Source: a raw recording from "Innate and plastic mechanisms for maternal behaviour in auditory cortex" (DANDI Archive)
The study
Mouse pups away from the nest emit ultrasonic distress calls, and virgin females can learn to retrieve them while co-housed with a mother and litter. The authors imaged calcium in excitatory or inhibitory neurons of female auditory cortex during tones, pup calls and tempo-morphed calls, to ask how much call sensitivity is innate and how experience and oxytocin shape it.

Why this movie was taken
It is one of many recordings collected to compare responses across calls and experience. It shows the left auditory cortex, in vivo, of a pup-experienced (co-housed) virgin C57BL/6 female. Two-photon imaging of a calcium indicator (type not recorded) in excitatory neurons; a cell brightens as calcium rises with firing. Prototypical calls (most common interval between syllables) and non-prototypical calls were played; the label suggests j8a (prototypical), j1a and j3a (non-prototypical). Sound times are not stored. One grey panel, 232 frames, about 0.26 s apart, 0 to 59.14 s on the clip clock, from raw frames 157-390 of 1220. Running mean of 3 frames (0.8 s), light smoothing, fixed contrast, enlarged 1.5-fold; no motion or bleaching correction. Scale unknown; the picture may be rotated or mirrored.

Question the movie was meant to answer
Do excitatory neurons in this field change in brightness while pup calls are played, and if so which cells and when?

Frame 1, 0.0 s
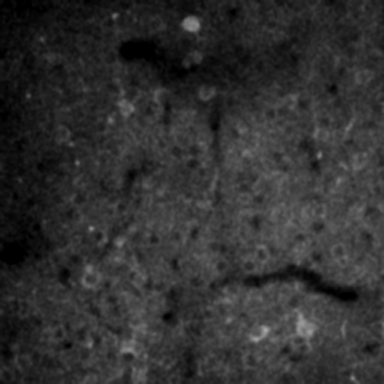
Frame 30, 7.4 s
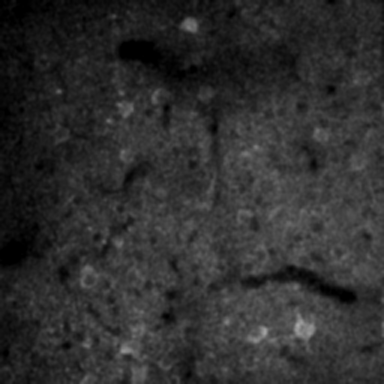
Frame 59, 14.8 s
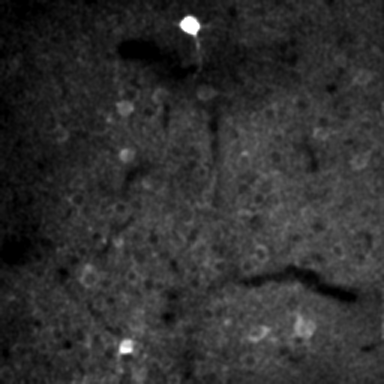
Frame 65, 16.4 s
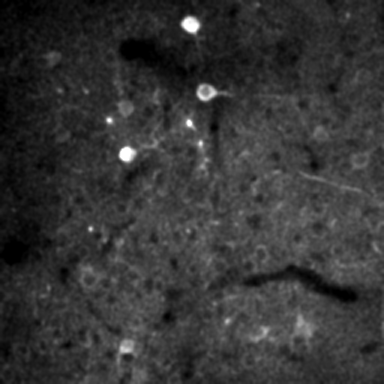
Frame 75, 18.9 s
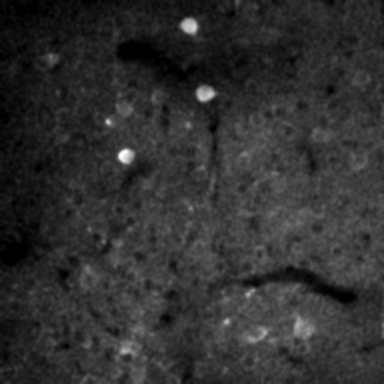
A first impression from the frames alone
A distant neurite punctum flashes at most of the times when the neuron left of the upper vessel fires. Seen: in the sampled frames this punctum is bright near 3.3, 15.1-16.9, 18.4 (weak), 26.4 (weak), 35.3-35.6, 43.0 and 55.6 s, and the neuron left of the upper vessel is bright or rising near the same times. Both are inconspicuous at 7.4-13.3 s and at 45.1 s. The clear exception is 47.1-47.9 s, when the punctum is bright and the soma is not. Inference: the punctum could be a distal dendrite or axon of that neuron, or part of another cell sharing its input. The exception would then be a local dendritic event or the sign of a second parent cell. The earlier notes treat these flashes as separate events.

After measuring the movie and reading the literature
Flashing speck probably not the named neuron's branch
In one minute-long movie of a mouse's hearing cortex, a bright speck often flashes when a far-off neuron does, but the match fails for part of the movie while a second, faint speck tracks the first better, so the neuron is a doubtful parent; no connecting fibre was traced.

The tests that would settle this, following the process through a z-stack and repeating the analysis on all 1220 frames with sound times, could not be run. What follows concerns one punctum and one soma in a 59 s excerpt, plus one other movie of the same field.

A small isolated spot in the left of this auditory-cortex field flashes 11 times, at a fixed position and in well-registered frames. The first reader noticed that it tends to flash when a neuron left of the upper vessel is active. Over the whole clip that is so: the correlation is 0.51, 0 of 202 circular shifts reach it, and 8 of 12 neuron onsets fall near a spot onset where 4 are expected. By a stricter rule the neuron rises at 6 of 11 flashes.

The step from timing to anatomy is not supported. Such agreement is common: 47% of 409 sites here, and 61% of 69 in another mouse, have a distant partner at least this good. It is also unstable: 0.67 in the first 26 s and -0.06 between 33.8 and 48.2 s, although both structures are active then. The neuron's largest event meets a middling flash, and the spot's largest flash meets a silent neuron. In the second recording one event is shared and two are the spot's own.

A faint spot at the dark left edge is a better match: 0.71, 0.77 and 0.82 in the three windows. A blind search in either window recovers it in the other and drops the neuron. Of 113 strong sites, this is the only one with so stable a distant match, and 0 of 13 time-shifted copies come close. It is not a scanning ghost.

Evidence against that reading must be stated. Event by event, the faint spot rises clearly at only 5 of 11 flashes (p 0.08), no better than the neuron. It is dim, and in the second recording the match is only 0.39. Some neuron-to-spot onset coupling remains after removing population activity. The chance that both spots are one process is therefore put at 50%, and that the neuron is not the parent at 70%.

Running-mean smoothing inflates correlations, but shifted controls share it; saturation affects three frames of the spot; focus drift may alter amplitudes. Grouping neurite fragments by correlation is established, with thresholds near 0.7-0.8, and boutons of one axon are known to differ. The source paper could not be opened. This is an ordinary finding, and a caution against assigning parent cells by eye.

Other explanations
1. P is a distal neurite of S (about 20%). For: 0 of 202 shifts; S rises at 6 of 11 P peaks; zero lag. Against: r -0.06 at 33.8-48.2 s, amplitudes inverted at 36.6 and 47.6 s, two P-only events in the second movie. Focus drift and unequal boutons of one cell (over tenfold) keep it alive.
2. S and P share input or sound drive (about 40%, compatible with the preferred view). For: residual onset coupling 0.38; the cell at x203,y170 matches P at 0.60, though it rises at only 5 of 11 P peaks, p 0.12. Not testable: no sound times; no periodicity, p 0.83; P and S hardly follow population onsets, 0.10 and 0.13.
3. Coincidence among busy traces (about 35%, also compatible). For: distant partners this good are common, and the pair was picked by eye. Against: shift tests.
4. A local dendritic event of S at 47.6 s (about 3%). Against: B also rises, +214 units at 47.4 s; no trace to S.
5. Motion or focus artefact making the flashes (about 5%). Against: fixed centroid and size, well-registered frames. Focus drift after 27 s may alter amplitudes.

Display and averaging: the 3-frame running mean and smoothing broaden events and raise all correlations; time-shifted data carry the same smoothing, so they cannot by themselves produce P-S or P-B coupling. Saturation clips 3 frames of P only. A 59 s excerpt of a roughly 312 s recording could by chance look coupled or uncoupled; this is the main weakness.

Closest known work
Nearest: PMC12121936 (opened, passages read): groups far-apart neurite regions by activity correlation, r about 0.8 within a recording or > 0.7 in two environments as ground truth. Same: the inference used here. Differs: CA3 axons; P-S fails those thresholds, P-B passes about 0.7 in one recording but not in the second (0.39). Nothing new in kind is left; only this particular pair.
PMC12488484 (opened, passages): boutons on one visible axon share most transients, some unique. Differs: traced axon, striatum.
PMC6974354 (opened, passages): layer 5 soma and tuft highly coupled, branch-only events rare. Differs: identified single neurons.
PMC6664352 (opened, review passages): bouton signals from one cell vary over tenfold, so one bouton is a poor guide to its parent.
PMC5614559 (opened, passages): thalamic boutons in mouse auditory cortex; no soma pairing.

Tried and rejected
Lag analysis: flat near zero. Kernel test P to S: null p 0.09. Nearby sites x85,y90, x48,y226 and ring cell x88,y268: r 0.01, 0.02, -0.10 with P. Punctum x131,y202 as a third partner: 0.82 early, 0.18 later. Punctum x333,y221: shares 47.6 s, fails early. Scan ghost for B: rejected. Sound periodicity: none. Per-event count as support for B: came out weak, 5 of 11, p 0.08. My first draft's statement that P stays below saturation: wrong in 3 frames. First registration attempt failed, redone.

